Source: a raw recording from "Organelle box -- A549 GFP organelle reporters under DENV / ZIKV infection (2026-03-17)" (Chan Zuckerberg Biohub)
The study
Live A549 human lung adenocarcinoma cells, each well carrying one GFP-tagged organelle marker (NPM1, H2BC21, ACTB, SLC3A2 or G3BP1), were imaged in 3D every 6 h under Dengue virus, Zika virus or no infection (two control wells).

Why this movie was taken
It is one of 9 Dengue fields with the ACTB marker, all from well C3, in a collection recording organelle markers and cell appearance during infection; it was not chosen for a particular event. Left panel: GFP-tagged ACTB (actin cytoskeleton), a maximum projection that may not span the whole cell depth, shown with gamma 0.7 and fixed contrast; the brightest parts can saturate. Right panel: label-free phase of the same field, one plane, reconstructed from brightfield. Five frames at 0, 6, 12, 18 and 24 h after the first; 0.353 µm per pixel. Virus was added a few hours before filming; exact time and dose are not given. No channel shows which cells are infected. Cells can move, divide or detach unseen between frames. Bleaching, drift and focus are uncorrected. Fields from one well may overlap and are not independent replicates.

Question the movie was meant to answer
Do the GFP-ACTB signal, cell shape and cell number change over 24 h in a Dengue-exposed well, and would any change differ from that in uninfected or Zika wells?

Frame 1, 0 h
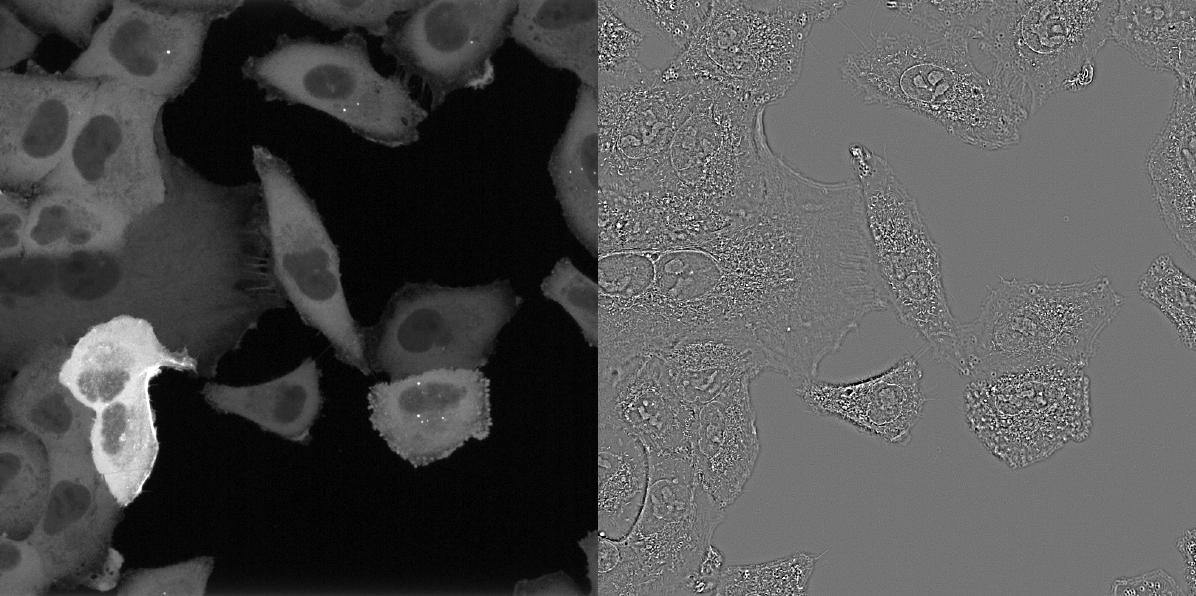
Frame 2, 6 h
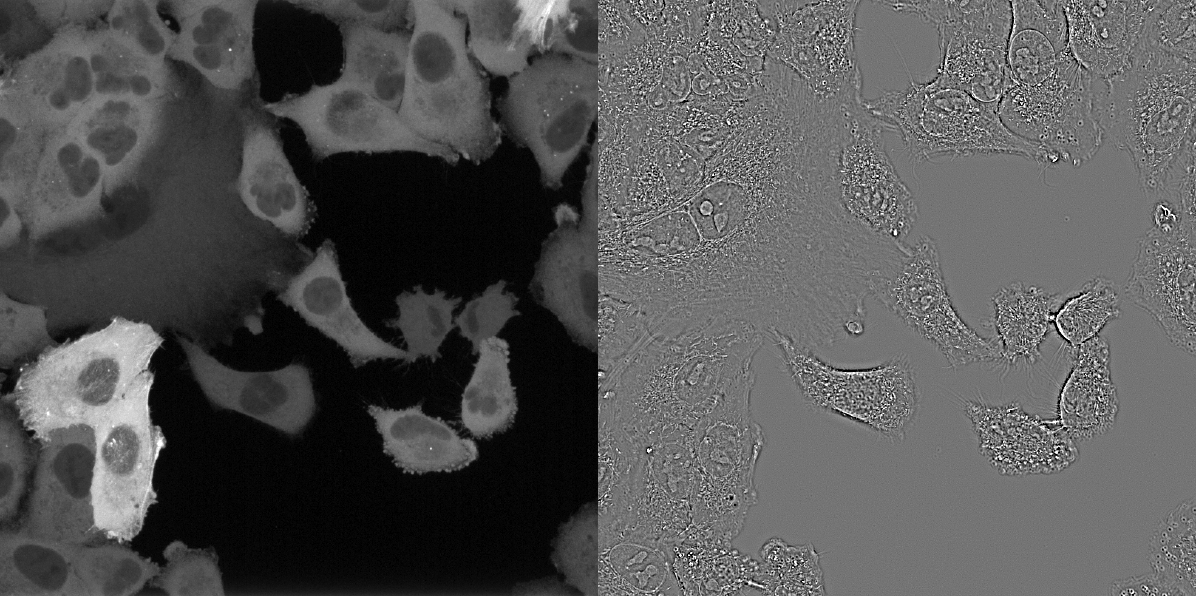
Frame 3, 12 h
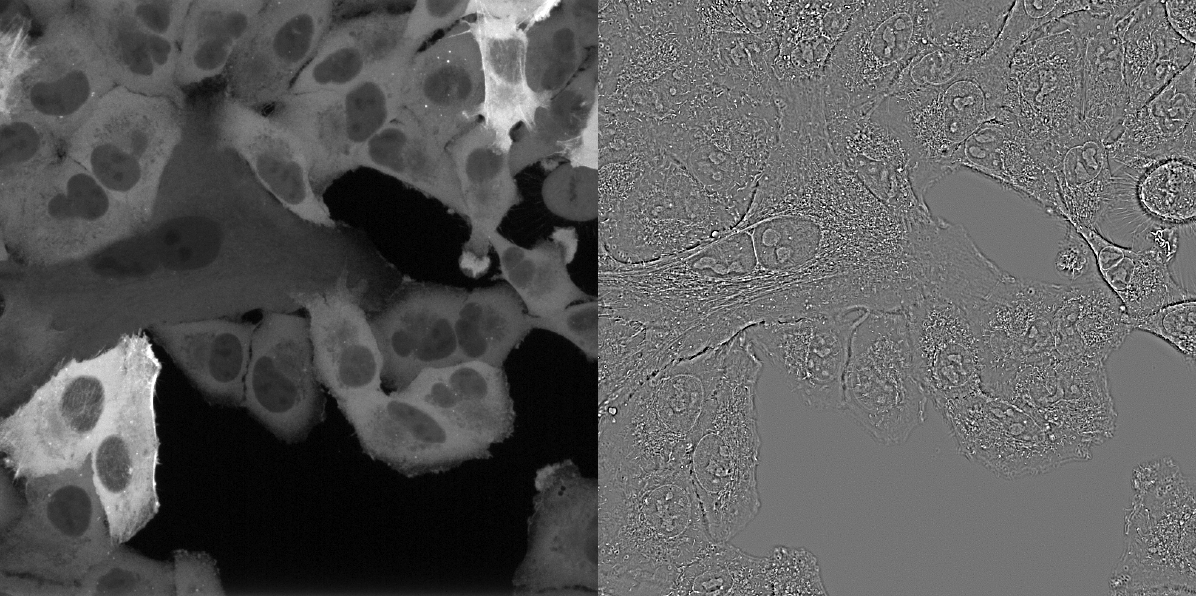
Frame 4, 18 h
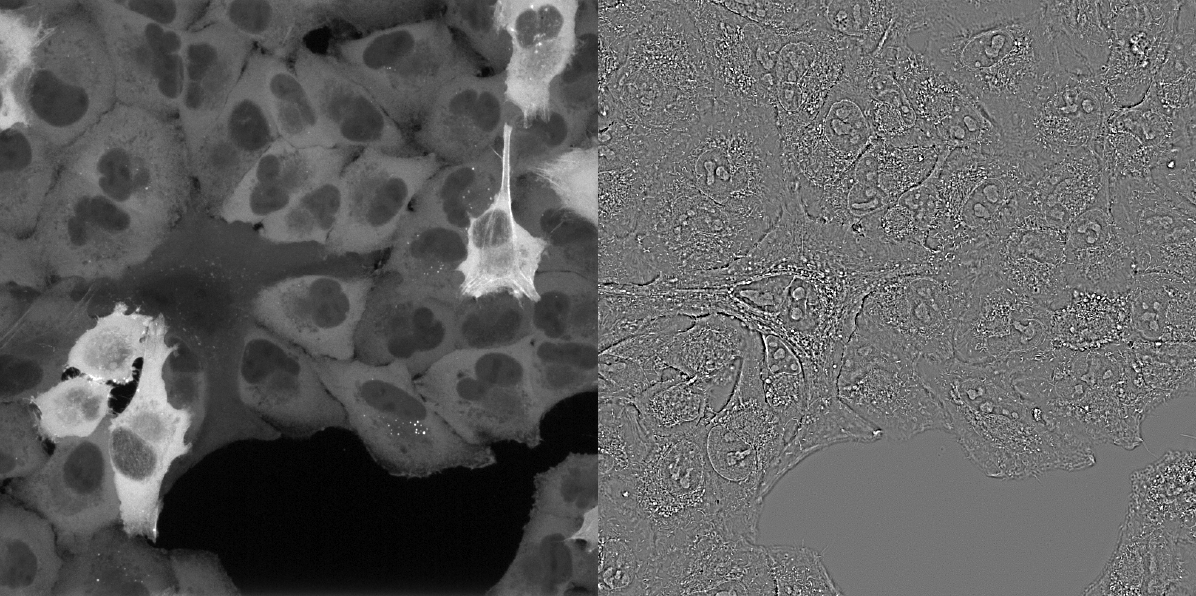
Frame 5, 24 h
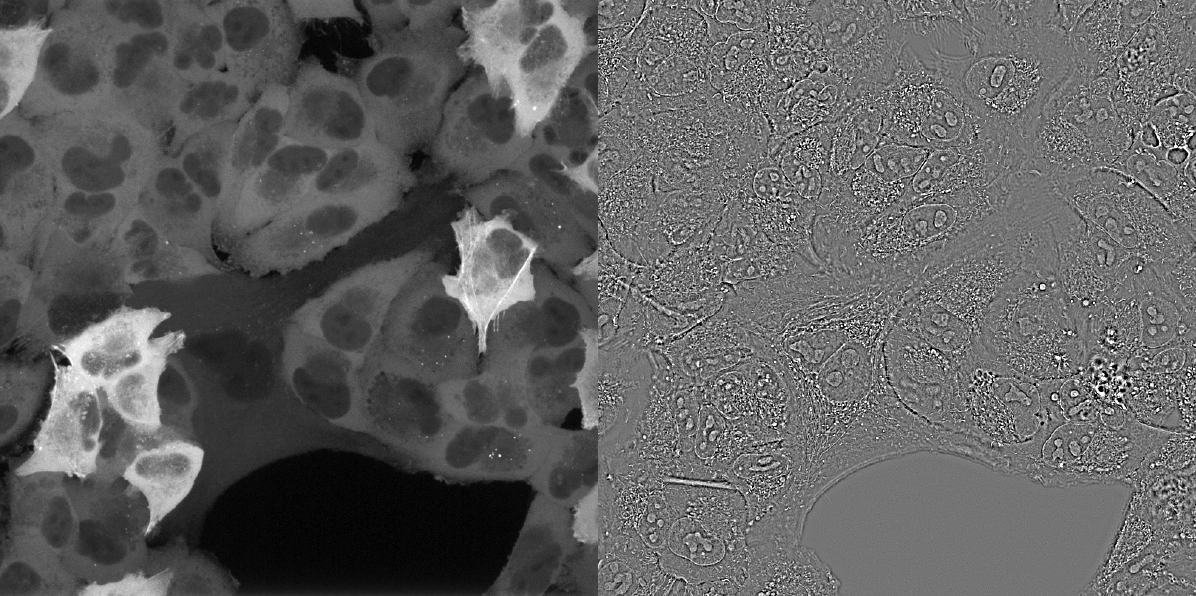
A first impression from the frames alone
Large actin-excluding vacuoles appear late in a still attached cell. Frames: several round compartments exclude GFP-ACTB and have sharp phase outlines while the nucleus and attachment look intact; no such set is evident earlier. Established: ER-derived vacuoles are reported for Zika, and swollen endosomes or macropinosomes can look similar. Inference: this could be an early cytopathic sign in a Dengue-exposed cell. With infected cells unmarked and one cell affected here, stress or crowding remains possible.

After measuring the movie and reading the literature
Large vacuoles appear late in Dengue-exposed lung cells
By 24 hours of filming, one still-attached lung cell in each of two of three Dengue-exposed fields held large compartments around its nucleus that shut out actin; a Zika-exposed field had similar ones and two uninfected fields had none, but nothing shows that these cells were infected.

Not tested, and not testable here: whether these cells are infected, and which membrane bounds the compartments. There is one Dengue well and one Zika well.

At 24 h one spread cell at the right edge of this Dengue field has three clear rounded compartments, plus a weaker slit, beside a nucleus with normal-looking nucleoli. They are sharp-rimmed in phase and low in GFP-actin: 87-97, against 212-248 in adjoining cytoplasm and 6-18 in open gaps. The best two are about 5 µm across in GFP. None are visible there at 0-18 h. The observation is real, but the cell is cut by the frame and its compartments follow a border, so covered pockets between cells remain possible.

A second Dengue field gives the clearer example. One flat multilobed cell without large vacuoles at 18 h has at least five crescents around its nuclei at 24 h, inside continuous cytoplasm; the largest two are about 64 and 63 µm². Three other cells there have honeycombs of small vacuoles. Large compartments thus occur in 2 of 3 Dengue fields (one cell each), in the 1 Zika field (about three cells, at least one already at 18 h) and in 0 of 2 uninfected fields, which are as crowded. DENV_3 has only a band of small droplets.

Measurements are mixed. Candidates with both a GFP dip and a strong phase rim rose from 18 to 24 h in DENV_7 (27 to 44), DENV_1 (22 to 53) and ZIKV_7 (42 to 61), but hardly in DENV_3 (17 to 19); the uninfected fields went from 10 to 6 and from 13 to 22. A rise in dark phase vanished once scaled to overall contrast, and GFP-dark counts alone do not separate the groups. The quadrant score, 9 of 16 exposed against 0 of 8 uninfected, was not truly blind. The support therefore rests on a few unmistakable cells, not on a field-wide statistic.

A maximum projection could make a covered gap resemble a vacuole, but not the ring inside the DENV_1 cell; pure artefact is unlikely because two channels agree. The best reading is intracellular vacuolation, possibly virus-associated. Swollen ER is a candidate; endosomes or macropinosomes fit about as well.

The record says nothing of this. The nearest opened papers report vacuolised Dengue-3-infected glioblastoma cells by electron microscopy and ER-derived vacuolation with tick-borne encephalitis virus or Zika. What is left is the live onset in one Dengue-exposed A549 cell: a new case of a known kind. Viral antigen with an ER-lumen marker, scored blind over all fields and replicate wells, would decide it.

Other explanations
1) Pockets between cells. For: the compartments sit on a border, and a junction-like dark spot is seen at 12 h at (518,133). Against: their GFP is well above open-gap level, and the DENV_1 ring lies inside one cell. A covered pocket would still fit the main-movie cell: 0.2-0.25.
2) Cell-in-cell space. For: some ZIKV_7 crescents wrap a round body. Against: the DENV_1 cell has several separate compartments around its own multilobed nuclei. 0.1 for the noted cell; higher for some Zika cells.
3) Swollen endosomes or macropinosomes. Fit the images about as well as ER; 0.3 among intracellular sources. Not testable here.
4) A difference between wells, stress or crowding unrelated to virus. Crowding alone is weakened: uninfected fields reach 0.95-0.96 coverage without large vacuoles, exposed ones 0.80-0.95. A stressed well is not excluded: 0.3.
5) Projection or phase artefact. A maximum projection hides vacuoles lying under or over cytoplasm, so it tends to lose them; it could make a covered gap look like a vacuole. One-plane phase can make rims, and overall contrast rose in exposed fields. Agreement of two channels makes pure artefact unlikely: 0.04. Excerpting at 6 h intervals hides how fast they form.

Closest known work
Nearest that I opened: PMC10476378 (passages read): Dengue-3 in U251 glioblastoma cells, vacuolised cells and hypertrophic ER by electron microscopy, strain-dependent, read there as apoptosis. Same: vacuolation with Dengue. Differs: fixed cells, other cell type, no onset followed.
PMC4018392 (passages read): tick-borne encephalitis virus in Caco-2, vacuolation without detachment at 48 h, rough-ER dilatation. Same: attached epithelial cells. Differs: virus, cell line.
PMC7508361 (passages read): Zika in human myoblasts, paraptosis-like vacuolation at 48 h. PMC9555206 (passages read): 217 of 247 Zika-infected neural progenitors vacuole-positive. PMC6971992 (passages read): review of ER-derived vacuoles in Zika. All: other virus and cells.
Monel et al. 2017 (PMC5470047): tried, not in the open collection; known here only through papers citing it. Massive ER-derived vacuolation with Zika.
PMC9640912 (live ER reporter in Dengue) and PMC10754076 (perinuclear ER clustering by flaviviruses): searched inside, no match for vacuoles.
Abstracts only: PMC8121593 (vacuolated monocytic phagocytes on Dengue exposure) and PMC9267113 (drug-induced methuosis in A549), a check.
Left as new: a live 18-to-24 h onset in one Dengue-exposed A549 cell.

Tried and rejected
Interior dark-phase fraction: rejected as vacuole evidence, because its 18-24 h rise vanishes after contrast scaling.
First spot detector: finds the clear DENV_1 case but also marks nucleoli and granular cytoplasm; 24 h density per 1e5 cell pixels 105, 128, 64 (Dengue), 168 (Zika), 46 and 67 (uninfected); DENV_3 equals control.
GFP-dark compact regions alone: no separation of groups, mostly nuclei.
Second detector with phase rim: recovers the main and DENV_1 compartments but still includes nuclei and cell edges, so its counts are candidates, not vacuoles.
ZIKV_7 was already high at 0 h on the dark-phase and spot measures, so a baseline difference contributes there.
DENV_1 already had some small round GFP holes and dark phase droplets at 18 h: small vacuoles are not strictly a 24 h event.

